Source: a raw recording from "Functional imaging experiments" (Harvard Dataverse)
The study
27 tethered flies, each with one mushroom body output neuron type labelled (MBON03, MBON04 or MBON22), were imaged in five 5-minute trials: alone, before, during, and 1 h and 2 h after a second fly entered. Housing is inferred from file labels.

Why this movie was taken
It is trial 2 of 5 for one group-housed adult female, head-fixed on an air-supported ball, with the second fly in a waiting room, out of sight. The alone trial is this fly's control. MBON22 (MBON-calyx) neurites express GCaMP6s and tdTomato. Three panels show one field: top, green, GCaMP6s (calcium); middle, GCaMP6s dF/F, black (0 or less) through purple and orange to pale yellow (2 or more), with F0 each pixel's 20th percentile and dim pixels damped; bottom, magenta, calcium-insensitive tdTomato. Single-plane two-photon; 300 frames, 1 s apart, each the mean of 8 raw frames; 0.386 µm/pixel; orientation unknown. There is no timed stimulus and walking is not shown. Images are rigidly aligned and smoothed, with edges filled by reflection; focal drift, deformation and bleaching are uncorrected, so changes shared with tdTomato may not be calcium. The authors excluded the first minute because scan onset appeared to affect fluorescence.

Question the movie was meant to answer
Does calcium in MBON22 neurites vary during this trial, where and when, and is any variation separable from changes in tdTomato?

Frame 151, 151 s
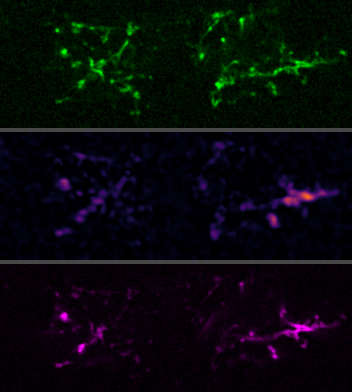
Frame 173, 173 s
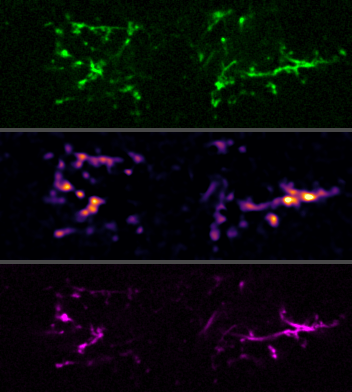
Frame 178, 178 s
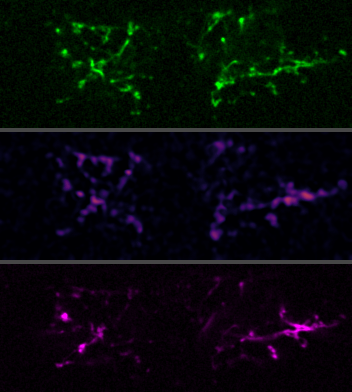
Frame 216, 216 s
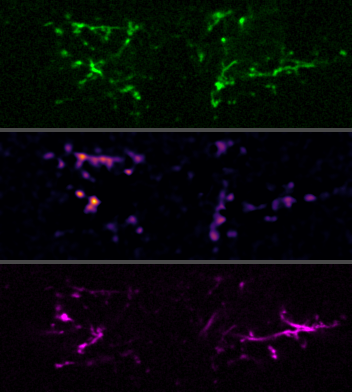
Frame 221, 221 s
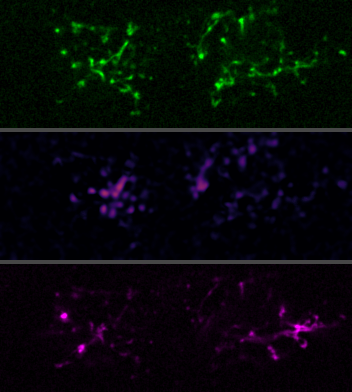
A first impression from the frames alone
TdTomato-rich neurites on the two sides fluctuate as if they were one unit, possibly a single bilateral cell. Seen: in a fly with no timed stimulus, GCaMP6s in these neurites rises and falls together across the gap (173 s peak, 185 to 220 s low, 241 to 253 s plateau, 293 s peak) while tdTomato barely changes. The notes give a correlation of 0.99 with no lag at 1 s. Known: MBON22 is described as one cell per hemisphere, so such tight synchrony needs a shared driver. Bilateral unpaired octopaminergic neurons such as OA-VUMa2 also reach both calyces. Inference: either common Kenyon cell, APL or state input coordinates the pair, or the line also labels one cell spanning both calyces. The intermingled tdTomato-poor neurites do not follow, which argues against a laser or gain fluctuation.

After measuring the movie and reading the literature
Left and right fibres fluctuate almost as one
In one fly brain imaged without any timed stimulus, one set of labelled nerve fibres on the left and right brightened and dimmed almost identically in all five recordings, clearly apart from the fibres woven among them in four of the five; whether this is one cell or two was not tested.

What cannot be settled comes first. Cell identity needs single-cell labelling or a stack of this brain, the cause needs a perturbation, and the imaging site needs the source Methods, which I could not find. All evidence is from one fly and one field.

Seen: processes rich in tdTomato, two swellings on the left and a thick neurite with side branches on the right, rise and fall together. In this movie their GCaMP-to-tdTomato ratio swings about threefold on both sides, while tdTomato changes by about 20-30%. Focus was the obvious worry, because the plane jumps between 93 and 113 s and tdTomato itself correlates 0.85 across sides. After removing five tdTomato components from GCaMP, the left-right correlation is still 0.989, and 0.963 on frame differences; background gives 0.03. The two sides agree as well as two halves of one side, and the effect holds in the earlier plane.

The synchrony repeats in 5 of 5 trials (0.88-0.99), but stands apart from the poor neurites in only 4 of 5. At 2 h the rich signal is weak, 6%, and the poor fibres agree equally well, 0.87. The poor fibres are also not silent elsewhere: they share a weaker signal across sides, which I cannot assign to calcium or residual movement.

Averaging to 1 s and smoothing raise any correlation, so the identity of the two sides holds only at that resolution. A phase estimate puts the right side later by 0.05-0.17 s in all five trials, mostly within its error.

Inferred: the first reader offered a common driver or a contaminating bilateral cell. Published anatomy offers a plainer route: a single MBON22 (MB-CP1) sends terminals to the crepine on both sides. If the field is the terminals rather than the calyces, one MBON22 appears on both sides. The 63 um spacing fits this by my recollection only. Against it, the rich set is lateral on both sides, as a mirror-image pair would be, the sets differ several-fold in relative tdTomato, and the small lag is consistent. I give one cell 0.60, two tightly driven cells 0.35, optical causes 0.05.

The nearest paper opened, PMC4273437, gives the anatomy; what is left as new is the activity in this fly. The synchrony is real, and its likeliest cause is ordinary. The practical point is conditional: if the authors' masks cover all neurites, which I did not examine, they mix two sets with different activity. Neither the record nor the passages I read report it.

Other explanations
(1) Two homologous cells sharing Kenyon cell, APL, modulatory or state input, or coupled electrically: 0.35. For: mirror-symmetric positions; small consistent lag of the right side; the 1 s average of a slow indicator hides fast differences; poor neurites also share a weaker signal across sides (0.61-0.91 after regression). Against: agreement at the noise ceiling and equal fold-swings.
(2) Off-target bilateral cell such as OA-VUMa2: counted above (0.23). For: two sets differing in R/G and dynamics; OA-VUMa2 and OA-VPM5 are listed as calyx neurons. Against: nothing marks its identity, and bilateral MBON22 terminals suffice.
(3) Focus movement, deformation, or the alignment: 0.03. For: tdTomato is itself correlated across sides (0.81-0.87 in four trials, 0.78 at 2 h) and its components explain 14-58% of rich GCaMP variance. Against: synchrony survives the regression and is present in two focal planes.
(4) Laser, gain or display effect: 0.02. Against: background -0.07 to 0.14 with the rich set; poor neurites do not follow it in four trials.
Scan onset: the first minute was excluded from the five-trial tests.

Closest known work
Nearest: PMC4273437 (passages read). One MBON-calyx per hemisphere; dendrites in calyx, pedunculus and lateral horn; terminals bilateral in the crepine; OA-VUMa2, OA-VPM5 and MB-C1 listed as calyx neurons. Same: anatomy that could make the two sides one cell. Left as new: activity, namely near-identical unstimulated calcium on both sides, and a second set that does not follow it.
PMC12889419 (passages read; published version PMC13537232 seen in search only): in larvae, mushroom body modulatory inputs respond symmetrically to unilateral odour, Kenyon cells almost only ipsilaterally, some output neurons keep laterality. Differs: larva, stimulus-evoked; MBON22 not mentioned in the passages read.
PMC4273436 (passages read): MBON22 count and the MB242A driver.
PMC7909955 (passages read): connectome; lists MBON22 and OA-VUMa2.
PMC10225628 (abstract only): larval calyx output neurons respond to high odour concentration.
PMC8741211 (opened, word search gave no match): APL in calyx.

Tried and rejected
- Focus artefact: tested by tdTomato regression in all five trials and by two focal planes in the main one; rejected for the rich set in four trials, undecided at 2 h.
- 'tdTomato-poor neurites do not fluctuate together': dropped. They share a weak left-right signal after regression in 5 of 5 trials (0.61-0.91). In the alone trial both sides dip at 143-152 s (G/R 0.82, 0.80) while tdTomato also falls. Whether this is calcium is undecided.
- 'No lag can be measured below 1 s': dropped. A phase estimate that recovers an imposed 0.5 s gives 0.05-0.17 s, right later, in 5 of 5 trials; window ranges include zero in 3 of 5.
- First automatic mask failed at 2 h; replaced by a rank-based one.
- Processing as cause: averaging 8 raw frames and smoothing raise correlations and hide fast differences, so '1.00' holds only at 1 s. Smoothing is unlikely to reach across 63 um, and averaging acts equally on poor neurites. A common denominator effect in G/R is excluded by using GCaMP alone after regression.

